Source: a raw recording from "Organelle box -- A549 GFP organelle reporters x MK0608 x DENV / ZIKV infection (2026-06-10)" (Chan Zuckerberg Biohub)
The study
Live A549 human lung adenocarcinoma cells carrying one GFP organelle marker and one mCherry virus reporter are imaged with or without dengue or Zika virus, in the antiviral MK-0608 (blocks viral genome replication) or its solvent DMSO.

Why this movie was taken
It is one field of well 05, uninfected with 30 uM MK-0608, one of nine such fields; fields may overlap and are not independent replicates. Companion movies show uninfected DMSO and Zika-infected wells with either treatment. Top left: GFP-SEC61B (endoplasmic reticulum), maximum projection that may not span the cell depth. Top right: label-free phase, one plane. Bottom left: mCherry pAL17, a ZIKV translocation sensor; from general knowledge, such sensors are ER-anchored and enter the nucleus when cut by viral protease. Bottom right: merge, GFP green, mCherry magenta. Spinning disk, 0.352 µm per pixel, four frames at 0, 6, 12 and 18 h after the first frame; no clock is printed. Fluorescence is downsized, gamma 0.7, fixed contrast, and may saturate; no bleaching, drift or focus correction. Cells can move, divide or detach unseen between frames.

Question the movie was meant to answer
Without virus but with the drug, how do the ER marker, the sensor's distribution and the cells look over 18 h, and does anything change?

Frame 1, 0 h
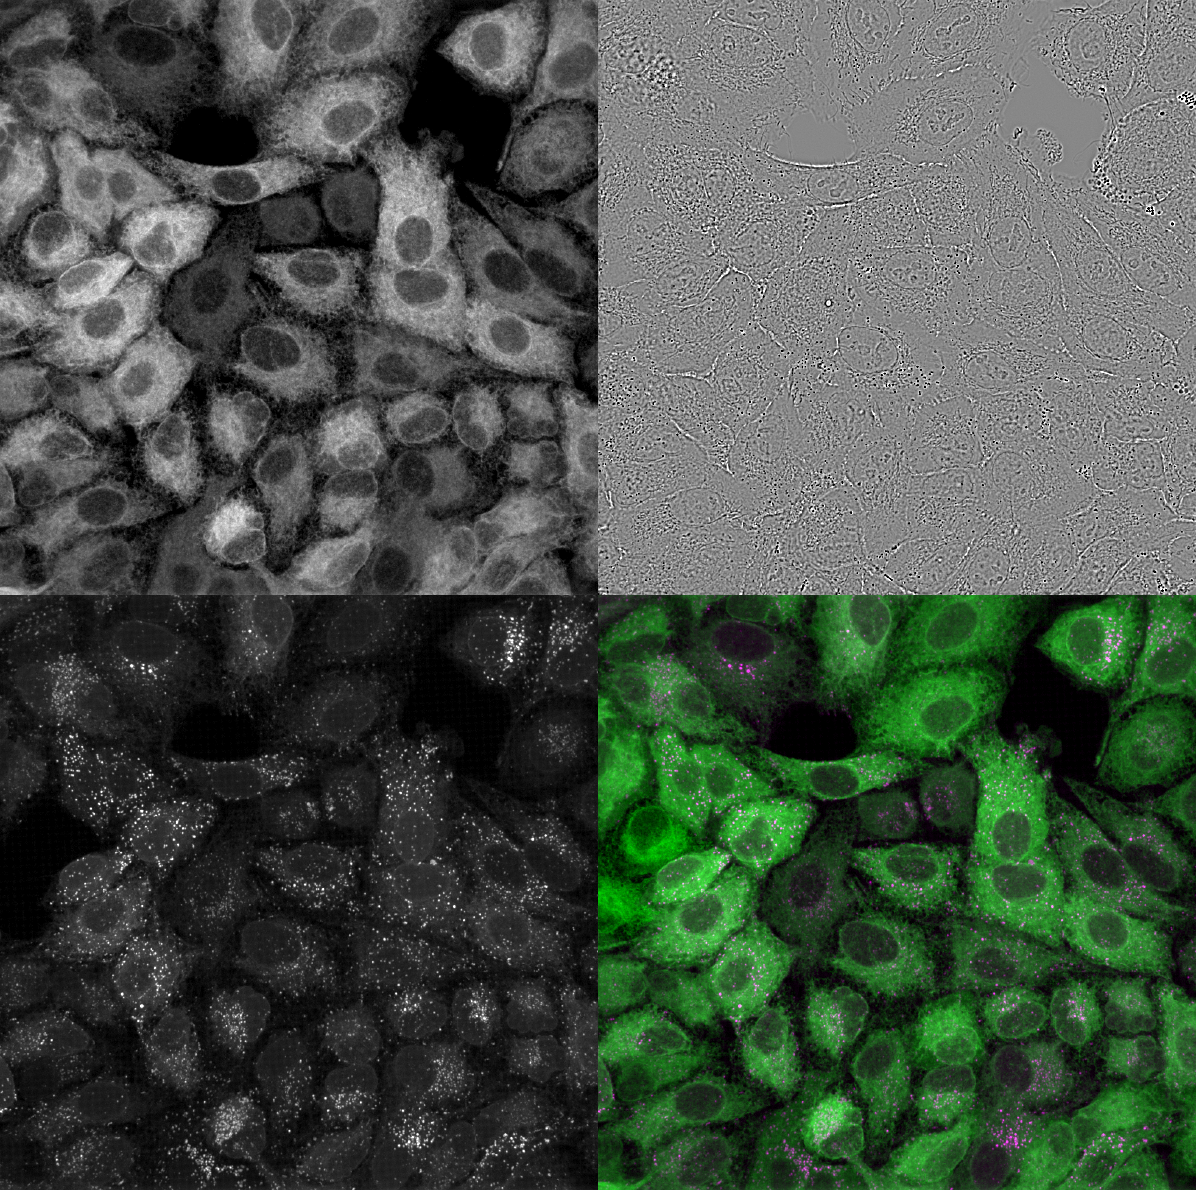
These A549 lung carcinoma cells form a nearly confluent epithelial sheet, with a few cell-free gaps. Each cell's ER is continuous with its nuclear envelope; SEC61B, a subunit of the protein-translocating channel, marks it. Sensors of this type are known to stay ER-anchored until flaviviral protease cuts them and frees the fluorescent protein to enter the nucleus [PMC9640912]. MK-0608, a nucleoside analogue, is known to inhibit the viral polymerase [PMC4862633]. With no virus here, the well tests whether the drug, over time, disturbs the ER, sensor or cells.

At the start, the cells look healthy: they are flat and attached, with visible nucleoli in phase. SEC61B fills the cytoplasm as a dense network thinning toward the cell edges and outlines many nuclei. Its level varies widely between neighbours, probably reflecting uneven transgene expression.

The sensor occupies two pools. A faint one follows SEC61B: in the brighter cells it forms a fine network and rims the nucleus, as expected of intact, ER-anchored sensor. The other is many cytoplasmic puncta, scattered in some cells and clustered beside the nucleus in others, which do not follow the ER; they are probably mCherry in lysosomes, where its fluorescence is known to persist [PMC3931630], or aggregates. Nuclei are typically a little dimmer than the cytoplasm, about 0.8 of its level, as expected without protease. About two cells at one edge of the field have SEC61B but almost no mCherry, so they probably lack the sensor and cannot report on cleavage.

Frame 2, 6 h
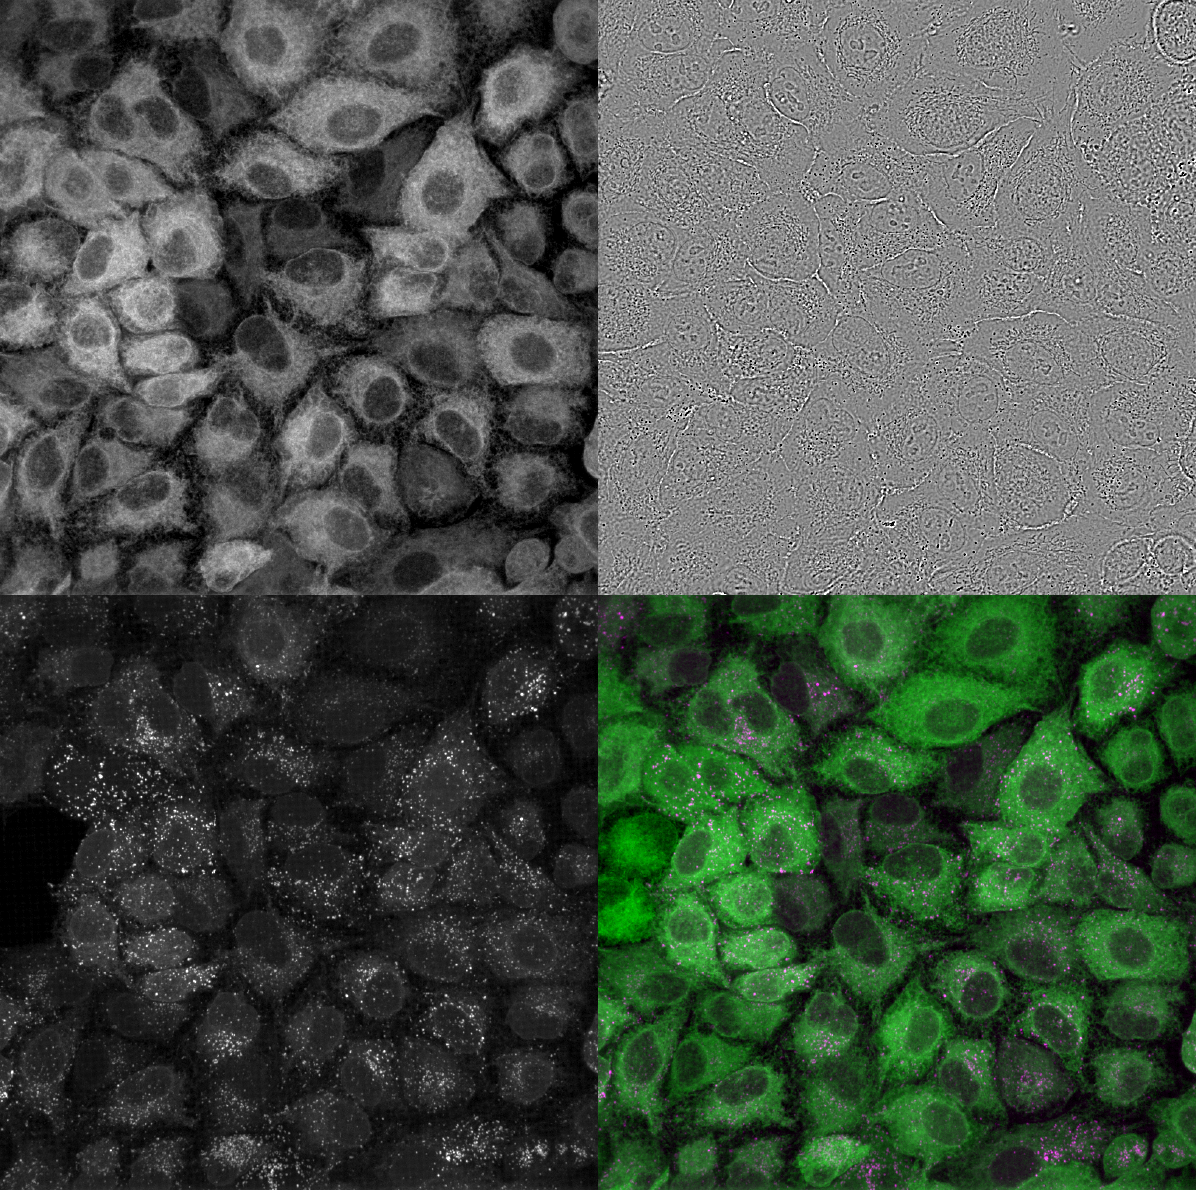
The A549 sheet has closed its gaps: both cell-free spaces in the upper part of the field are now covered by SEC61B-positive cytoplasm, part of the larger one by a dim cell, and phase shows continuous cells there. Neighbours have also shifted and changed shape, so the cells probably crawled and spread into the free space. Division has probably contributed. At the lower edge of the field two small, round cells of similar size lie against each other, each with a bright phase rim, best explained as sisters just out of mitosis. Two small, bright cells also adjoin a larger bright cell where two large bright cells were before, and may be daughters of one of them. Another rounded cell near the top could be entering mitosis or loosening; six-hour sampling cannot tell.

SEC61B still forms a fine network that outlines nuclei, without obvious swelling or collapse. The sensor keeps both its faint ER network and its puncta and clears no more into nuclei than before, consistent with no viral protease. The drug has therefore not visibly stopped movement or disrupted the ER by 6 h, though a subtler slowing would need the DMSO comparison.

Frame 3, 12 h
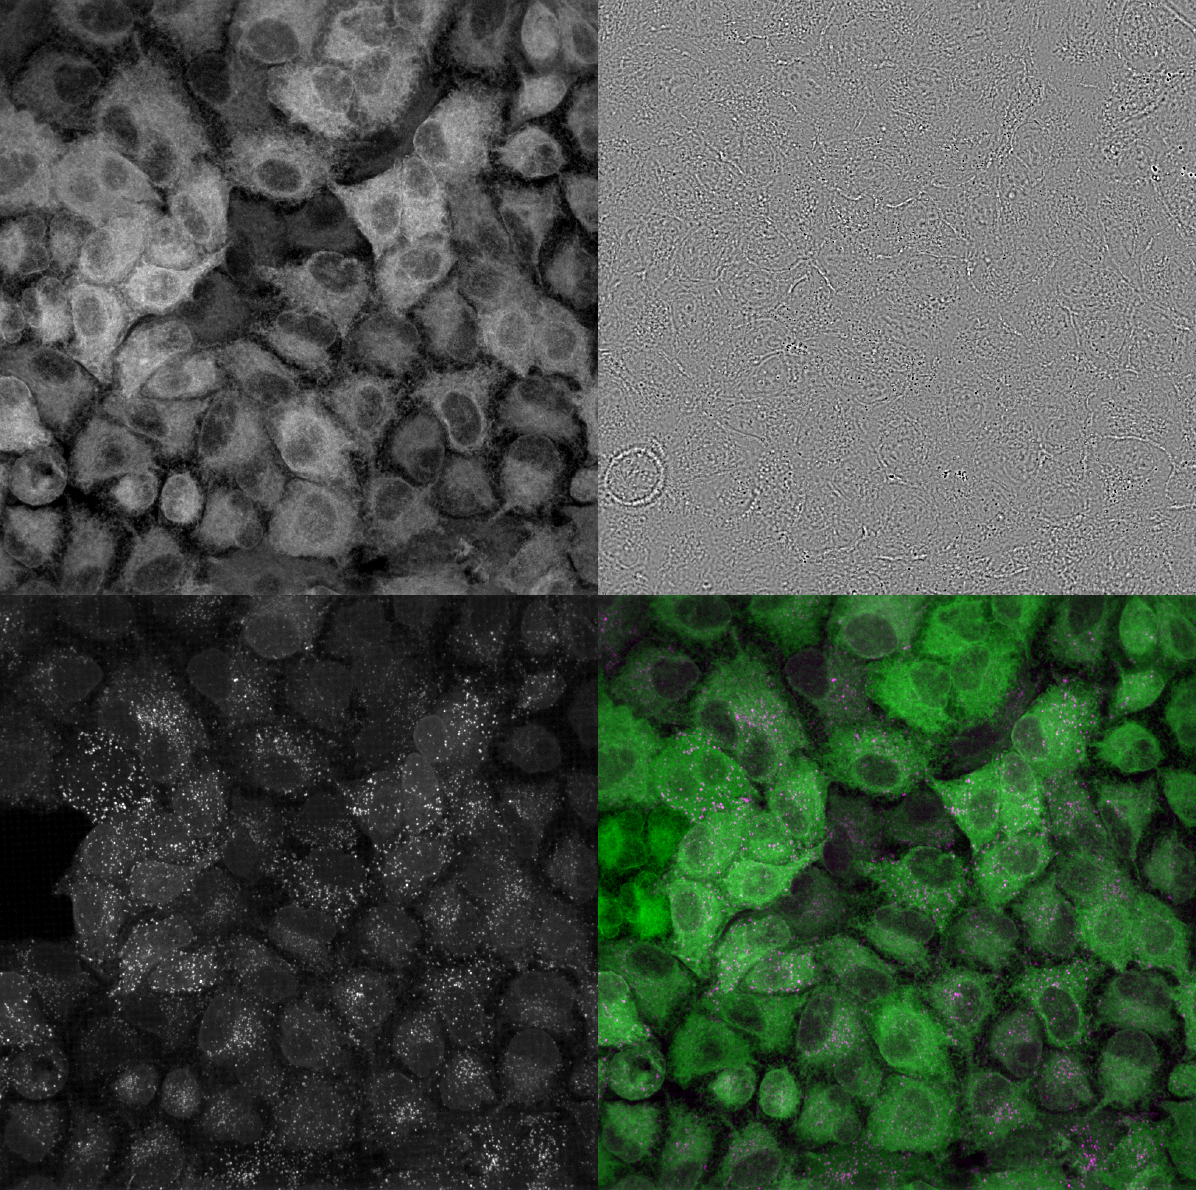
The A549 cells are probably proliferating despite the drug, and the sheet is packing more tightly: a rough count gives about 80 cells in the field, against about 60 at the start. The sensor-negative cells at one edge of the field act as a natural lineage tag: about two large ones have become about four smaller ones within nearly the same area (about 1,160 against 1,030 µm²), best explained by division, although migration from outside the field is possible. The two bright, puncta-poor SEC61B cells near the top have also been replaced by a tight cluster of smaller ones, some with lobed nuclei, again suggesting division, but six-hour gaps prevent firm tracking. Elsewhere, neighbours have rearranged, so motility continues.

One strongly rounded cell near the edge of the field has lost its SEC61B nuclear rim and has an irregular ER-poor area inside, so it is probably in mitosis. Two nearby cells are small and compact and may be newly divided, and there is no widespread loss of cells.

SEC61B still forms a reticular network around nuclei. Sensor puncta persist in the cytoplasm. Nuclear mCherry has edged up to about the cytoplasmic level, but SEC61B signal over the same nuclei has risen too, so cytoplasm above and below them probably contributes as cells crowd and thicken; this is not the strong accumulation expected from cleavage. Phase has lost contrast, probably through focus, so fading nucleoli are not evidence of nucleolar stress.

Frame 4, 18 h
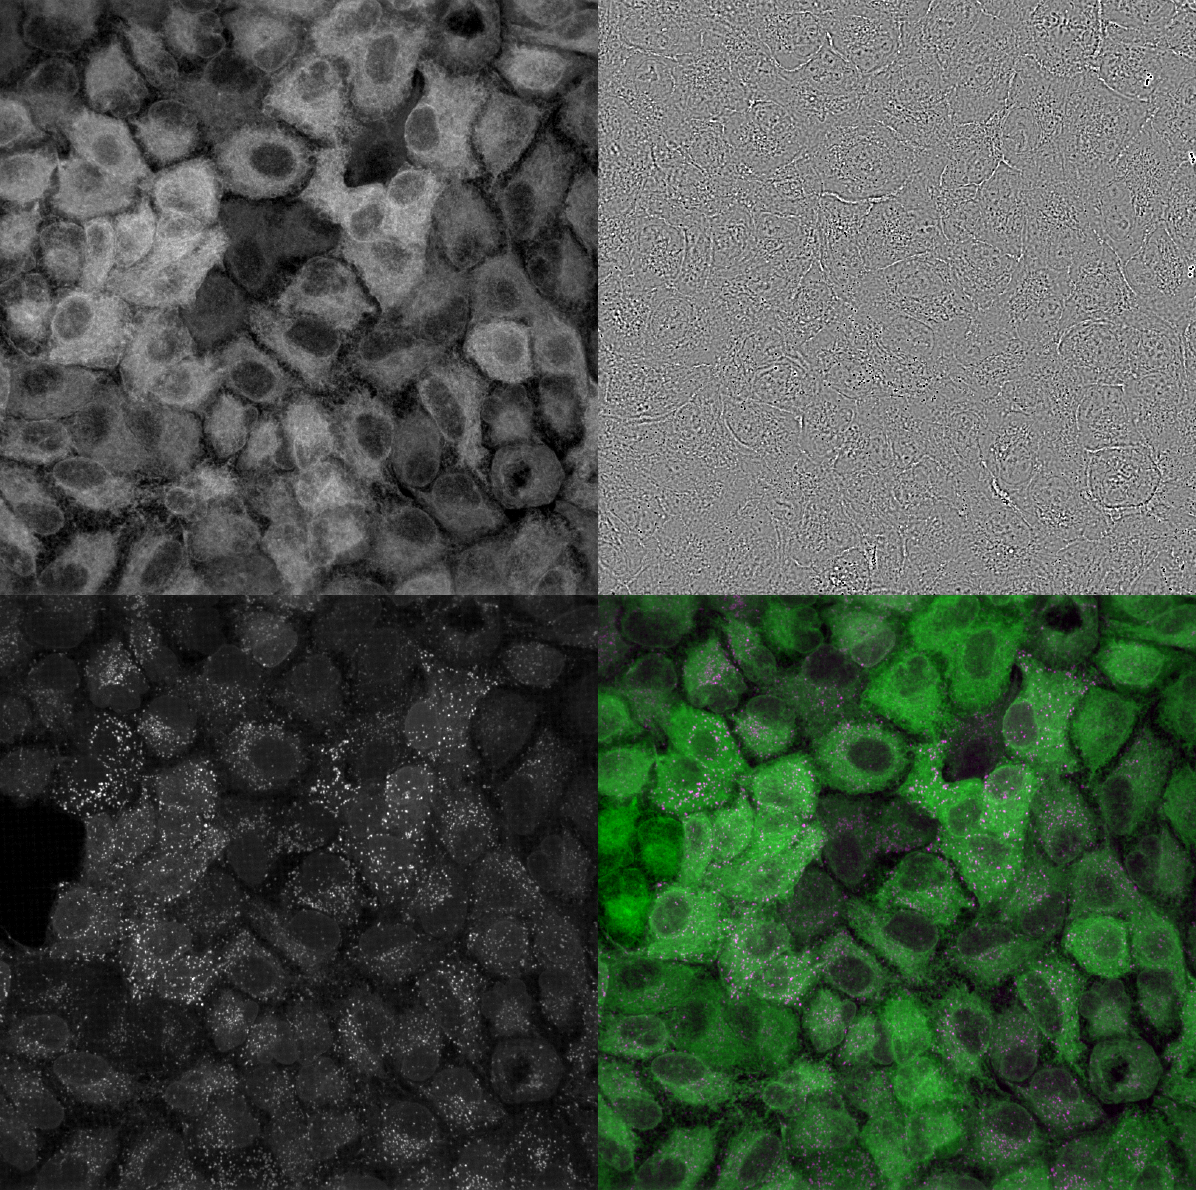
The A549 cells are still cycling after 18 h in the drug. One strongly rounded cell near the edge of the field has an irregular, SEC61B-free centre with no nuclear rim, and phase shows fine threads around it, probably retraction fibres. This fits mitosis: known from other work, the nuclear envelope breaks down and ER is packed around a largely membrane-free zone that holds the spindle [PMC9066052]. A second cell near the top has a similar dark centre. The rounded cell seen at 12 h had the same look, and flat, attached cells now occupy its place, so mitosis is likelier than detachment, though its fate was not seen.

The sensor-negative cells remain a coherent patch with no clear further doubling, while neighbours keep shifting and the field now holds nearly 90 cells by rough count. Interphase cells retain fine ER around intact nuclei, and sensor puncta stay cytoplasmic, though fewer of them are very bright. Nuclear mCherry is typically still no higher than cytoplasmic. A few nuclei in the upper sheet are modestly brighter than their surroundings, and one or two elsewhere reach about 1.5-fold; these are weak exceptions rather than a spreading cleavage signal. Overall, this field shows no obvious drug damage, but slowed division cannot be excluded.

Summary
A549 cells form a crawling, dividing epithelial sheet. SEC61B, part of the ER's protein-translocation channel, marks an ER continuous with the nuclear envelope. Sensors of this type stay ER-anchored until viral protease frees the fluorescent protein to the nucleus [PMC9640912]; MK-0608 inhibits the viral polymerase [PMC4862633].

At 0 h the sheet had gaps, reticular ER, and mCherry in two pools: a faint one following the ER and nuclear rim, and bright puncta, probably lysosomal or aggregated. By 6 h cells had covered the gaps, probably by spreading and crawling, and a pair of small round cells looked newly divided. By 12 h the sheet was denser (about 60 cells rising to about 80, and nearly 90 at 18 h, by rough count), and about two sensor-negative cells had become about four in nearly the same area. At 12 and 18 h, rounded cells with SEC61B-poor or SEC61B-free centres suggested mitosis; flat cells later occupied the place of the 12 h one. Throughout, interphase ER stayed reticular around intact nuclei, and puncta stayed cytoplasmic. No division was followed from start to finish.

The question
Largely answered for this field. The ER keeps its network and nuclear rims, without obvious swelling or collapse; mean SEC61B signal is steady, and only the brightest cells dim (about 17%), which bleaching, focus or dilution by growth could explain. Typical nuclear-to-cytoplasmic mCherry is 0.82 at 0 h, 0.99 at 12 h and 0.93 at 18 h, against about 3.7 in a Zika-infected DMSO field at 18 h, so there is no widespread cleavage-like signal. What changes is the sheet: gaps close, cells crowd and some divide. Two uninfected DMSO fields show the same gap closing, crowding, rounded mitotic-looking cells, puncta and ER, so no effect here needs the drug to explain it. In Vero cells the same compound was not toxic up to 357 µM [PMC4862633]. One well per condition and six-hour gaps cannot exclude slower division.

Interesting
1. *Faint nuclear mCherry without virus.* A few nuclei at 12 and 18 h are slightly brighter than their cytoplasm, and one or two reach about 1.5-fold at 18 h. Across nuclei the ratio rises with the SEC61B signal over the nucleus, so overlying cytoplasm in thicker, crowded cells probably explains much of it; background cleavage in single cells remains possible. Low confidence. Test: z-stacks, with an uncleavable sensor as control.

2. *Two sensor pools.* The faint pool follows SEC61B, as anchored sensor should; this local match is lost in Zika-infected cells late on. The puncta do not follow the ER. Their number holds steady over 18 h while the very bright ones fall by about 30%, perhaps through bleaching, focus or sharing out at division. Lysosomes may be taking up the sensor by ER-phagy or other turnover, where mCherry fluorescence persists [PMC3931630]. The pattern is clear, the puncta's identity uncertain. Test: LAMP1 co-labelling, bafilomycin, or blotting for free mCherry.

3. *A sensor-negative patch.* SEC61B-positive cells at one edge of the field stay free of mCherry puncta while going from about two to about four by 12 h without the patch clearly enlarging. Similar cells occur in the DMSO wells, so the drug is not needed for the loss. They may be clones that silenced or never received the sensor, and would be missed as infected. Fairly confident about the loss, less about the lineage. Test: minute-scale tracking, genomic PCR for the sensor, and infection with viral-antigen staining.

